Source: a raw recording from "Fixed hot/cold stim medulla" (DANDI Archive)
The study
Live larval zebrafish are imaged by two-photon microscopy while the water flowing past them is warmed and cooled, to ask how neurons of the medulla (hindbrain) represent hot and cold.

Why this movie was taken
It is one of many recordings; optical planes were recorded one after another, each during its own run of the same roughly 18 min temperature sequence. Not chosen for its content; it may be uneventful. Fish 89, 7 days post fertilisation, nac -/-, Elavl3-H2B:GCaMP6s; plane index 3, aimed at the medulla, possibly including neighbouring regions. The indicator sits in neuronal nuclei: each small spot is a nucleus, brighter when its neuron is active. One grey panel, 171 frames, 0-1068 s, each a 6.3 s average (15 raw frames), so faster changes are blurred; 0.893 µm pixels. Approximate temperatures: 24.7 °C at 0 s; 18.2 by 76 s; 25.4 by 100 s; 23.8 by 133 s; 31.4 by 159 s; 28.5 by 192 s; 34.4 by 220 s; 32.0 by 317 s; 17.7 by 410 s, held to 495 s; 25.4 by 539 s, held to 624 s; 33.2 by 664 s; 32.1 by 739 s; 25.2 by 805 s; near 24.8 to 865 s; 17.8 by 920 s, held to 970 s; 29.7 by 1004 s; 25.1 by 1049 s; 31.6 at 1068 s. Light smoothing, fixed contrast; no motion or bleaching correction; focus may drift; orientation may be rotated or mirrored.

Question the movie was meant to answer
Does nuclear calcium fluorescence in this plane change with water temperature, and if so, in which cells and when?

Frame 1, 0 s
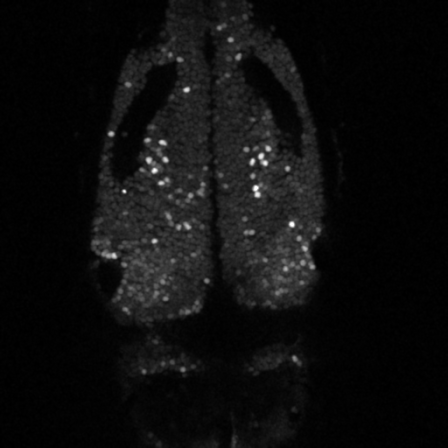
The medulla relays and transforms temperature information. In larval zebrafish, thermosensory neurons of the trigeminal and dorsal root ganglia detect warming or cooling and send axons into the hindbrain. From other work, hindbrain neurons there convert this input into heating- or cooling-related signals, some tracking level and others change, which help adjust swimming. Spiking opens calcium channels, and calcium reaching the nucleus brightens H2B-GCaMP6s, a slow report that outlasts the spikes. The experiment asks which neurons follow heat, cold or their rates of change, starting with cooling to 18.2 °C by 76 s.

At 24.7 °C, most neurons sit at low nuclear calcium: densely packed dim nuclei fill both halves of the brain beside the dark midline, and elongated nucleus-poor areas flank them, probably neuropil. A sparse minority is bright, including loosely matching clusters on the two sides, which suggests bilateral populations with ongoing activity. The narrowing end probably leads to the spinal cord, so the separate cell bands beyond the broad end may belong to a more anterior region. One frame cannot separate activity from high indicator expression, nor tie any bright cell to temperature; scanning onset might also have excited some neurons.

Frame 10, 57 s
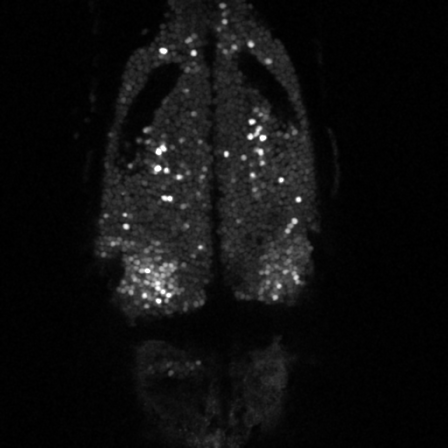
Dozens of neurons in the lateral part of the broad end become active together as the water cools. Their nuclei are modest until 25 s, clearly brighter at 38 s and still rising at 57 s, when the stronger side has about doubled its mean signal while the matching patch opposite has gained less than half. A short chain of neurons just behind the weaker patch joins by 50 s. Trigeminal cold input could drive this, and the slow climb fits sustained firing accumulating as nuclear calcium, but one cooling ramp cannot exclude swimming, arousal or spontaneous activity. The dense packing would suit cerebellar granule cells, but equally small sensory interneurons of the dorsal medulla, with which the patches are continuous; their identity is a guess.

Some neurons near the midline, and one in the weaker patch, are bright at 13 s and dim within about 25 s, perhaps after a response to scanning onset. The bilateral clusters beside the neuropil are active from the start but brighten by almost half between 25 and 57 s, so they probably share the cold drive rather than simply expressing more indicator.

The plane shifted between 0 and 13 s, so individual cells in the first note cannot be followed; comparisons start at 13 s.

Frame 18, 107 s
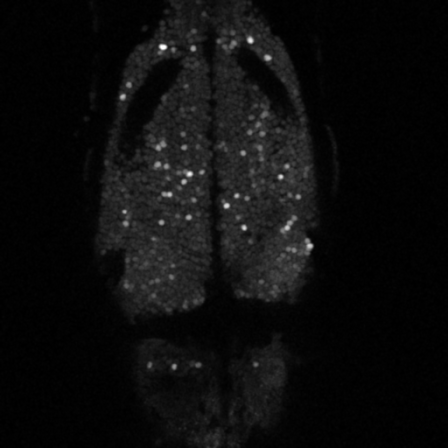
The lateral patches behave like a cold-driven population: their neurons keep gaining nuclear calcium until about 75-82 s, when the water is coldest, fade by 88 s as it rewarms, and are nearly silent at 101 s, once it is back near 25 °C. Both sides peak and fall together, strengthening the case for cold input over spontaneous activity. Most of the fall is over by 94 s, before the view changes much. Cold level and cooling rate remain inseparable, because cooling ends exactly as the coldest point is reached.

A loose column of neurons beside the midline joins only near 75–88 s, perhaps needing deeper cold or sustained input. Neurons at the lateral edge of the weaker patch and in the anterior band brighten around 82–88 s, and several remain bright at 107 s, a possible warming response.

The clusters beside the neuropil also climb until about 75 s and then fall to less than half by 107-113 s, which fits a second, more medial cold-driven population. However, tissue moved, and some single bright nuclei swap between 101 and 107 s, so focus drift may contribute.

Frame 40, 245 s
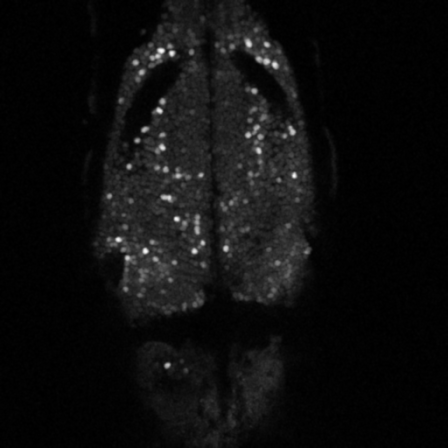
Warming now recruits medullary neurons on both sides, in at least two phases. Within about 5-10 s of heating onset, a few neurons at the rear margin of the stronger lateral patch switch on (138 s), followed by cells at the outer edge of the weaker patch by 144 s; the first group grows into a compact band by 163-176 s. The view hardly changes between 132 and 138 s, so the onset is not a focus effect, and it supports the warming response suspected earlier. These neurons lie mostly 15-20 µm closer to the spinal end than the cold-recruited ones, so each patch probably has separate cold and warm cells side by side. A few anterior-band neurons, first bright during the earlier rewarming, are bright again from 144 to 182 s.

By 245 s the weaker patch has largely quieted although the water is still above 32 °C, so its neurons more likely follow warming or adapt than report heat level. Neurons around the spinal end of both neuropils are instead clearly more active than at 201 s, as is a short column near the midline on one side. They could carry sustained heat, arousal or swim drive.

The plane shifted between about 138 and 151 s and again at 220 s, perhaps through movement, so the burst of bright neurons at the 34.4 °C peak partly reflects different cells entering focus.

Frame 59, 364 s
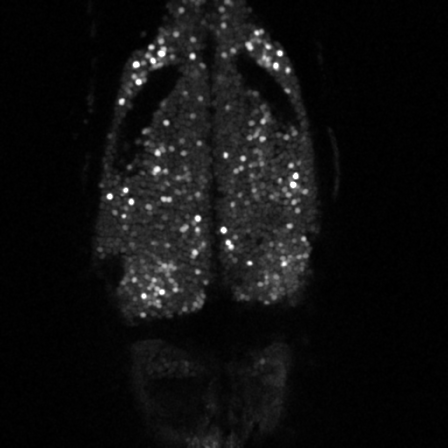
Cooling now recruits medullary neurons before the water is cold. A tight group beside the midline is bright by 327 s, near 30 °C, and cells across the midline join by 346 s. Some neurons in one lateral patch brighten over the same period; about fifteen in the other are strongly active at 364 s, near 25 °C, a temperature at which the patches had fallen nearly silent during rewarming. This favours sensitivity to cooling, or to relief from heat, over absolute cold. The plane drifts between 346 and 364 s, so the late patch burst needs caution, but the midline group appears before the drift and persists through it.

Chains just medial to the neuropils stay only moderately active through the heat and into early cooling, about half as bright as in the first cold, so they do not look like heat cells. The spinal-end clusters brighten by about half during the hot plateau, before cooling begins, and then climb further to 364 s. Sustained heat therefore cannot be their only drive; slow integration or arousal that outlasts the heat would fit. A bilateral burst near the midline at 283 s, gone by 289 s without a matching temperature step, probably reflects swimming or arousal; tissue distortion at 251 and 302 s shows that the fish moved during this period.

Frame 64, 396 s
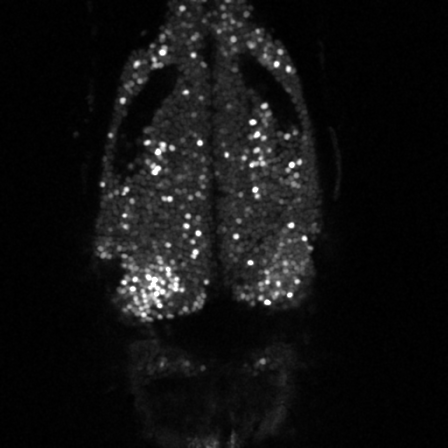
As the water falls from about 25 to 20 °C, medullary activity passes from neurons recruited early in cooling to neurons that engage deeper into the cold. The stronger lateral patch gains nuclear calcium steadily, with dozens more neurons bright by 390-396 s, and the opposite patch follows more weakly. This repeats the side bias of the first cooling, so the response looks reproducible, though cold level and ongoing cooling still cannot be separated.

The early midline group fades from 377 s and is nearly silent on one side by 390 s, while neighbours across the midline brighten, resembling the late-joining column of the first cooling. Spinal-end clusters reach their strongest level around 364-377 s, near 25-23 °C, and then dim, so early cells probably signal the onset of cooling or relief from heat, then adapt.

Chains medial to the neuropils strengthen from about 383 s, as they did in the first cooling, which supports a cold drive that they share with the patches. Many nuclei hold position during this exchange, but slow focus drift may contribute.

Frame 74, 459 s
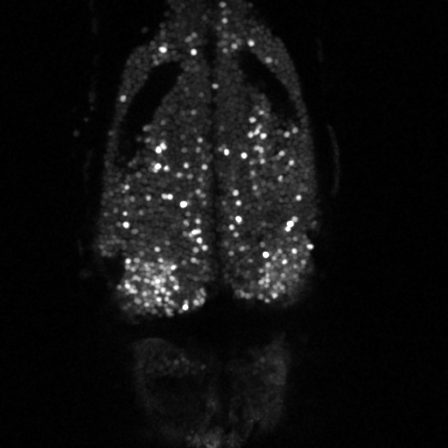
Holding the water near 17.7 °C from about 410 s finally separates cold level from cooling. The lateral patches remain active at 459 s, almost 50 s after cooling ended, whereas in the first cycle they went quiet within about 25 s of rewarming. Slow nuclear calcium decay alone therefore cannot explain this, and at least part of the population probably reports cold itself. The stronger patch is already softening from about 446 s, with fewer intensely bright neurons, consistent with partial adaptation.

Neurons beside the midline also carry a persistent signal. By 408 s the column on one side has gained a cell and others across the midline have joined; more are recruited by 440 s, and most stay bright, fitting the idea that they need deep or prolonged cold.

Spinal-end neurons do the opposite: they fade steadily through the end of the ramp and are near baseline by 427-440 s. The decline began near 377-390 s, well before cooling stopped, so adaptation or loss of drive in deep cold is likelier than a response to the end of cooling. Slow focus drift may have removed some of them.

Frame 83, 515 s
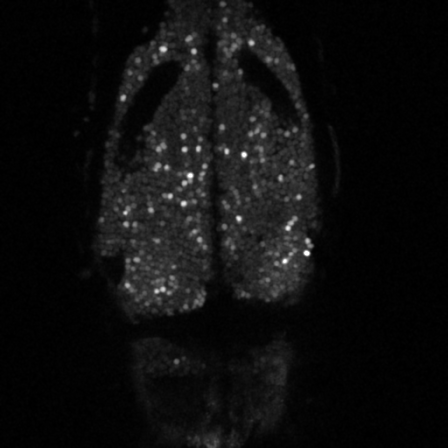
Rewarming switches off much of the cold population, and quickly. During the hold at 17.7 °C the stronger lateral patch only softens, with fewer intensely bright neurons by 490-496 s, as expected of adaptation to constant cold. The midline columns stay bright to 503 s, so they probably adapt less. By 515 s, about 20 s into rewarming, both patches and both columns have dimmed sharply, as have the chains medial to the neuropils.

The water is then probably near 21 °C, a temperature at which the patches were strongly active on the way down. These neurons therefore do not report cold level alone; warming may actively suppress them, or they combine level with direction of change.

A bilateral group near the midline toward the spinal end was already recruited by 484 s, during the hold, and is still bright at 515 s, so prolonged cold is a likelier drive for it than warming. Newly active neurons are fewer: scattered nuclei around the neuropils, and a cell at the weaker patch's outer edge by 509 s, again consistent with a warming response. Many bright nuclei hold position, but a small focus shift between 503 and 515 s could exaggerate the exchange.

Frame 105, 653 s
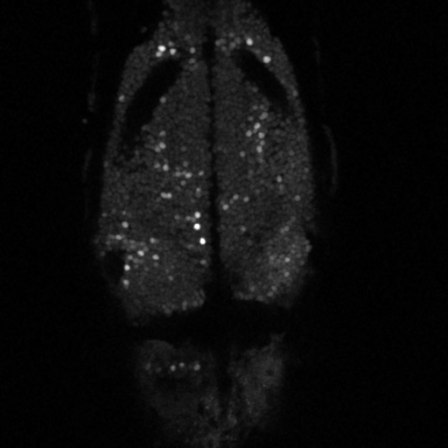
Warming drives a brief, lopsided burst, and the medulla then settles into sparse activity at constant temperature. At 540 s, just as the water reaches about 25 °C, dozens of neurons between neuropil and lateral patch are active on the weaker-patch side, with fewer opposite and columns flanking the midline. Nearly all are quiet by 559 s. The plane shifts then, but a similar view returns by 609 s with them still silent, so the quieting is probably real. They could signal warming or relief from cold; the asymmetry also allows a turn or swim bout.

During the 25 °C hold, a small set near the midline and medial to the neuropils stays active. A short row in the weaker patch is active by 590-597 s, about 30 s before heating, and is still active at 628 s, so these neurons do not report warming alone.

Renewed heating from 624 s brightens anterior-band neurons by 634-641 s and the compact group behind the opposite patch by 653 s, supporting reproducible warming responses. Three neurons beside the midline also become intensely active. The same positions were moderately active at 245 s and strongly active near 345 s, as the water cooled from the heat, so they cannot be pure warming cells. One persistently bright neuron across the midline fades.

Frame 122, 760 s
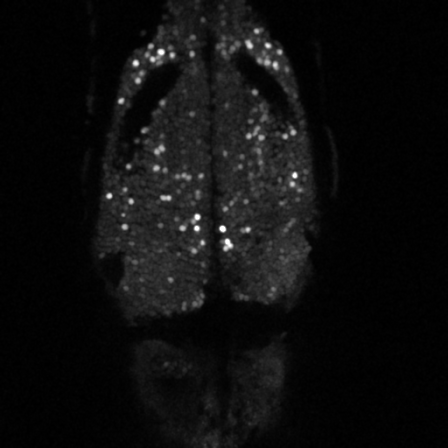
Sustained heat and its release now recruit different medullary neurons. After the water peaks near 33 °C at 664 s, the lateral patches brighten further by 672 s, then fade until few neurons remain active at 760 s. They adapt to constant heat as they did near 245 s, so they probably signal warming rather than heat level.

Spinal-end neurons around both neuropils do the reverse: they are sparse at 672 s, more numerous by 691-704 s and clearly active from 716 s on. Because they build up before cooling starts, as in the first hot period, slow integration of heat or heat-driven arousal would fit. The plane shifts around 685 s, but the view is then stable while they continue to gain.

Neurons flanking the midline fire together on both sides at 716 s, in steady heat, and subside. Between 741 and 760 s, as the water starts down toward about 30 °C, a compact group there becomes intensely active. On one side it occupies the same positions as the trio at 653 s and as cells that fired near 30 °C in the previous cooling. Cooling onset or relief from heat fits the present rise, but not the earlier firing in heat, so arousal or swim drive in warm water is a serious alternative.

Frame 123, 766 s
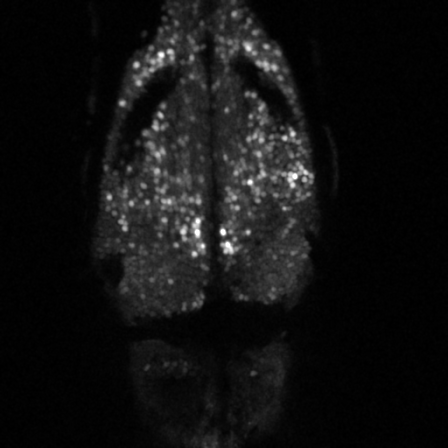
Neurons across most of the medulla fire almost together, a much faster and broader recruitment than the gradual temperature responses. Within one 6.3 s step the number of strongly active nuclei roughly doubles, with dozens joining on both sides, medial to the neuropils, among the spinal-end clusters and beside the midline. They are densest in a lateral group between neuropil and patch on the weaker-patch side, where the 540 s burst was also concentrated. The midline group that was already active keeps its positions and gains neighbours.

The water is only passing smoothly from about 30 to 29 °C, so temperature alone poorly explains such an abrupt onset. A swim bout or arousal, perhaps triggered by cooling or relief from heat, is likelier and would resemble the burst at 283 s. Both lateral patches and most other tissue at the broad end stay dim, which argues against a general brightness change.

Several nuclei look stretched, so the fish probably moved and some cells may have entered focus. But the landmark neurons that hold position suggest much of the recruitment is real. Its decay should help separate a brief motor event from a cooling response.

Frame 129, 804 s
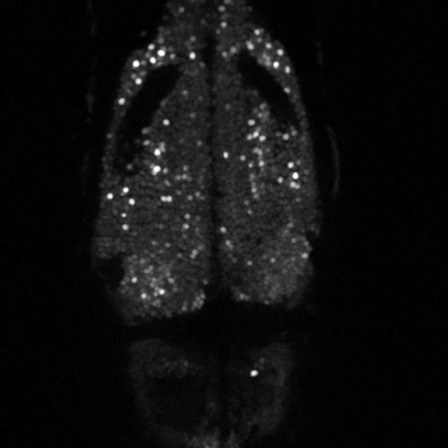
The broad burst behaves like a brief event: most neurons it recruited have dimmed by 773 s and are nearly silent by 779 s, while cooling continues smoothly. That favours a swim bout or arousal over a cooling code, though movement during the 766 s average may have mixed in cells from another depth. The group flanking the midline also quiets by 779 s, so its cooling-onset or heat-relief signal is transient or partly motor-related; one member brightens again around 792 s.

A slower response then builds in one lateral patch at the broad end: scattered neurons brighten from about 785 s, and perhaps ten to twenty are active at 804 s, near 25 °C, when the patch's mean signal is up by roughly a third. The opposite patch has hardly changed. With the view now stable, this strengthens the case that some patch neurons detect cooling itself, before absolute cold.

Spinal-end neurons keep strengthening to about 792 s, near 26.5 °C, and only then begin to ease. This repeats the previous cycle, when they also built up in heat, peaked partway down the cooling ramp and faded later, so neither heat nor cooling alone explains them. One anterior-band neuron becomes strongly active from 792 s, cause unknown.

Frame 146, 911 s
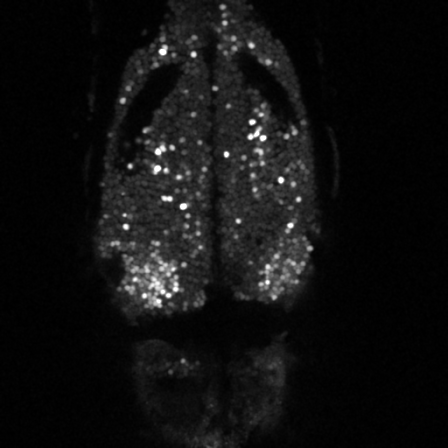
Cooling recruits the medulla's cold-responsive neurons for a third time, now from a constant baseline. During the hold near 25 °C, spinal-end neurons around both neuropils fade progressively by 854 s, leaving only a few bright. They built up in heat and outlasted it, so slow integration of heat or heat-driven arousal remains plausible.

The stronger lateral patch does not quiet during the hold; it gains active neurons by 842-854 s. This weakens my claim that its early rise reports cooling itself: slow integration, release from heat or ongoing activity could contribute. A focus shift between 842 and 854 s adds uncertainty.

Once cooling resumes near 865 s, the view is steady and both patches climb from 873 to 911 s, again more strongly on the same side. Medial-chain neurons also strengthen. A neuron near the midline appears by 892 s and is intense at 911 s, when a column beside it and one cell opposite have joined. Their late entry, near 21-19 °C, repeats the earlier order and supports a deeper-cold threshold.

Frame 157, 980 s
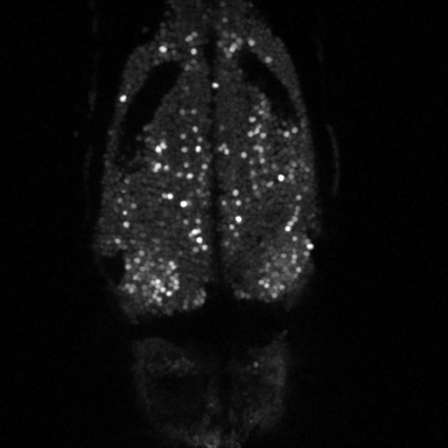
The cold hold again separates adapting neurons from persistent ones, and the first seconds of rewarming then switch off mainly the lateral patches. Both patches stay strongly active to about 948 s, more than 20 s after the water settles near 17.8 °C, then soften by 955-967 s. By 980 s, about 10 s into rewarming, they have dimmed abruptly, and medial-chain neurons weaken too. This repeats the earlier cycle and supports a combination of cold level and direction of change, perhaps with inhibition by warming.

Columns beside the midline do the opposite during the hold: they gain members on both sides from 924 to 955 s and stay largely active at 980 s, so they probably integrate prolonged cold or release their calcium more slowly.

A bilateral group near the midline, closer to the spinal end, starts by 961-967 s and strengthens by 980 s. It begins before rewarming, as its counterpart did late in the previous hold, which points to prolonged cold. One neuron at the weaker patch's outer edge brightens at 980 s; warming could drive it, but an edge neuron in about the same place was also active in the previous cold hold. A small focus drift between 942 and 961 s could explain some exchanged cells, including the lost anterior-band activity.

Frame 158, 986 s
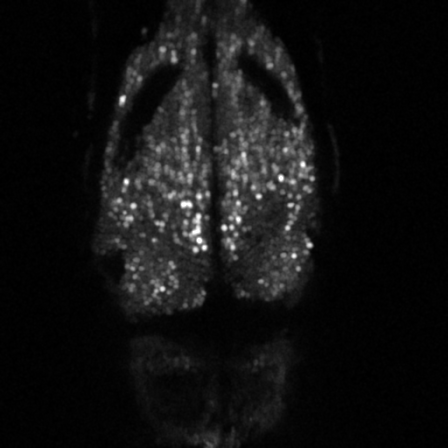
Neurons across most of the medulla fire together while the lateral patches keep shutting down. Within one 6.3 s step, dozens of nuclei brighten on both sides, from the spinal end to the midline columns, yet the stronger patch loses about a third of its bright neurons and the weaker one about half. This opposite change argues against a general brightness increase and fits cold-responsive patch neurons being silenced or released from drive by warming.

The water is near 22 °C and warming fast, so the burst could be a swim bout or arousal triggered by rapid heating, perhaps with a direct warming response. It resembles the 766 s burst, which came during cooling, favouring a shared motor or arousal component. The midline columns intensify and gain members, so prolonged cold cannot be their only drive.

Many nuclei nearer the spinal end are stretched lengthwise, so the fish probably moved and cells from other depths may be mixed in. Several landmark neurons, including the weaker-patch edge cell, hold position, so some recruitment is probably real.

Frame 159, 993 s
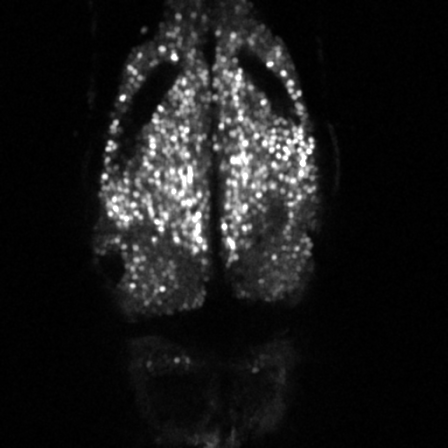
The medulla escalates into near-global firing: hundreds of neurons now have high nuclear calcium on both sides, about twice as many as at 986 s and against the dozens I noted in the 766 s burst, so 986 s was only the onset. Recruitment spans the spinal end, the strips outside both neuropils, the medial chains and compact lateral groups behind the neuropils, especially on the weaker-patch side.

The water is near 25 °C and warming by roughly 0.4 °C per second, so a strong swim or struggle bout, or arousal triggered by rapid heating, is likely. Direct warming responses may be mixed in. The slow indicator would also let calcium keep rising after a brief volley.

The lateral patches hardly take part: the stronger one changes little and the weaker one stays dim, again arguing against a general brightness change. The weaker-patch edge cell fades. Many nuclei medial to the neuropils are still stretched lengthwise, so the fish was still moving and cells from other depths are probably mixed in. Landmarks beside the neuropils hold position and the lateral groups show round nuclei, so much of the recruitment is nevertheless real.

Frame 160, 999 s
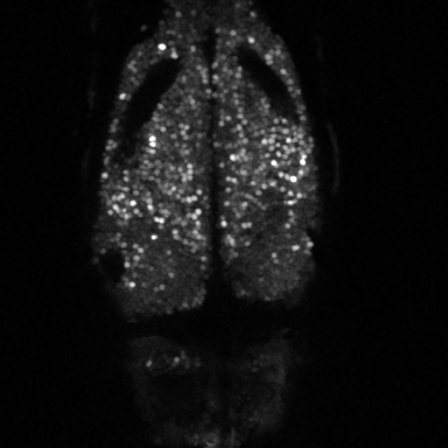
The near-global volley is already collapsing, although the water is still warming steadily through about 28 °C. Most neurons from the spinal end to the midline columns, and in the strips outside both neuropils, drop to modest nuclear calcium within one step. A pure heating code should have persisted, so a brief swim or struggle, or an arousal burst, fits better. The fall is fast for a nuclear indicator, and the medial nuclei, stretched at 993 s, are round again, so the end of the movement probably removed cells from other depths and exaggerates it.

Activity outlasts the volley in compact lateral groups behind the neuropils, densest on the weaker-patch side, where the lopsided burst occurred during the earlier rewarming near 540 s. These neurons may carry warming or a repeated motor bias. A pair medial to one neuropil also stays intense.

Both lateral patches continue to fall toward baseline. A neuron near the weaker patch's outer edge is bright, but it is not clearly the cell seen at 980-986 s, so it adds little to the case for a warming response there.

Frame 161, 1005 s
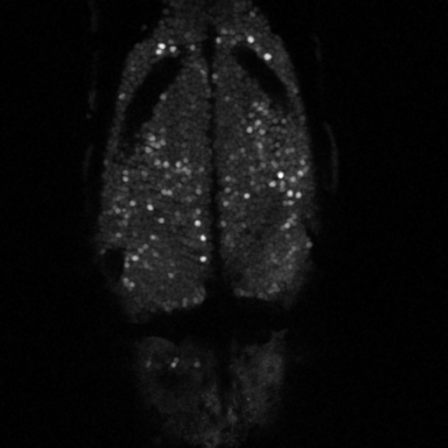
The medulla falls back to sparse activity as heating ends near 29.7 °C. Most neurons medial to the neuropils, and in the strips outside them, now have low nuclear calcium on both sides, so the volley outlived its onset by only about 20 s, which favours a transient motor or arousal event. Such a near-complete loss in 6.3 s is probably too fast for this indicator alone. Nuclei and a thin curved process visible at 999 s have vanished, so the plane has shifted and the persistence I assigned to the lateral groups and the medial pair cannot be carried forward cell by cell.

A short column of three neurons beside the midline is now bright. Two of them occupy positions of the trio seen during heating at 653 s, which makes a warming or heat response plausible, although those positions also fired as the water cooled from heat near 345 and 760 s. A few spinal-end neurons also stay intense beside otherwise quiet neighbours, and scattered lateral neurons remain active, mainly on the weaker-patch side. Both lateral patches stay largely silent, consistent with suppression by warming.

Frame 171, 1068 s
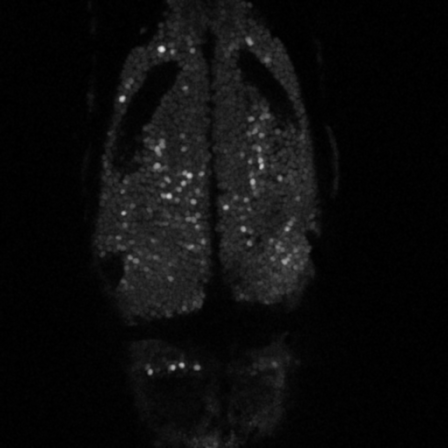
Brief cooling from 29.7 to about 25 °C lets warm-linked neurons fade but hardly engages the cold population. The trio beside the midline is still bright at 1018 s, reduced to one intense cell at 1024-1030 s, and silent at 1055 s, when the original view returns with its landmark neurons in place. Here it follows warming or heat with a lag expected of slow nuclear calcium, although the same sites also fired during earlier cooling from heat.

Both lateral patches stay near baseline through 1049–1055 s, with only a few bright cells, although similar temperatures found one patch clearly active during the longer descents at 364 and 804 s. Cooling through this range is therefore not sufficient by itself; duration, deeper cold or lingering suppression by the preceding warming may matter. The plane is displaced from about 1024 to 1049 s, so a weak response could be missed. A compact cluster between midline and neuropil stays active, and a medial-chain group opposite intensifies by 1049 s.

Nuclei stretch at 1024 s, so the fish probably moved. Between 1055 and 1068 s the plane shifts again during rapid warming to 31.6 °C. A few neurons in the weaker patch's warm-recruited part at 1061 s, and up to four in the anterior band by 1068 s, are bright as in earlier heatings, so warming is the simplest explanation despite the shift.

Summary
The larval medulla receives temperature signals from trigeminal and spinal sensory neurons (known from other work) and spreads them across populations with different timing. Cooling recruited lateral patches at the broad end in all three deep cooling ramps (57–75, 364–408, 873–911 s), always more strongly on one side, together with chains medial to the neuropils. Both softened when cold was held near 17.7 °C and dimmed within 10–20 s of rewarming (515, 980 s). Columns beside the midline joined later, in deeper cold, and outlasted the patches during the second and third cold holds. Warming recruited fewer neurons: bands at the rear and outer margins of the patches (138–176 and 653–672 s), which adapted, and anterior-band cells during several warmings (144–182, 634–678, 1055–1068 s). Spinal-end neurons built up during both hot periods, peaked partway down the following cooling (364–377, about 792 s) and then faded. Near-synchronous bursts at 283, 540, 716, 766 and 986–993 s resembled motor or arousal events; brief cooling to 25 °C at 1049 s barely engaged the patches. The imaged plane also moved with temperature, one way in cooling and back after rewarming, limiting cell-by-cell tracking.

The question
The movie answers partly. Nuclear calcium does change with temperature, most convincingly in the stronger lateral patch: sparse at 24.7 °C (0 s), dozens of active neurons during cooling (396 s), nearly silent in heat (760 s), and fading during rewarming (986 s) while most other neurons brightened. Its rise from 25 to 57 s and its falls at 82–94 and 496–509 s came while the view was nearly steady, so focus does not explain them. Its persistence at 459 s shows that cold level matters, while rapid loss on rewarming, and some activity near 25 °C during cooling (364, 804 s, but not 1049 s), suggest that direction and history matter too. Warming cells are fewer and less certain. A midline trio active in heating (653, and partly 1005–1018 s) sits at positions that also fired during cooling from heat (345, 760 s) and in steady heat (716 s), so it has no clear temperature label. Spinal-end and midline responses are mixed with probable movement or arousal. Focus shifts and unrecorded swimming prevent assigning a clear code to single neurons.

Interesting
1. The cold response is lopsided: the same patch gained about twice as much as the other in every deep cooling. In two other planes of this fish (index 8 and 16) the opposite side led slightly, if orientation is the same, so a tilted plane sampling different cells is likelier than a fixed sidedness of the brain. Imaging full volumes in many fish, and cooling each side separately, would test this.

2. Patch neurons stay out of the 986–993 s volley, continuing a decline that began late in the hold and sharpened at rewarming. Another recording of this fish (index 8) shows a near-global volley at 993–999 s of the same heating ramp, so rapid heating probably triggers it. Warming or motor-related inhibition could silence the patch, or it may simply lose cold drive; I am less confident in inhibition. Recording the tail and eliciting swims at constant temperature would separate motor effects; blocking inhibition or recording membrane voltage during rewarming would test the rest.

3. Spinal-end neurons accumulate activity in heat, peak during the following cooling and fade within about a minute of that peak, in both hot periods. They could store recent heat history or a lasting arousal state. The timing repeats; the cause is uncertain, because heat and cooling follow each other in a fixed order. Repeated heat pulses of different length, with tail tracking and focus correction, would distinguish these.

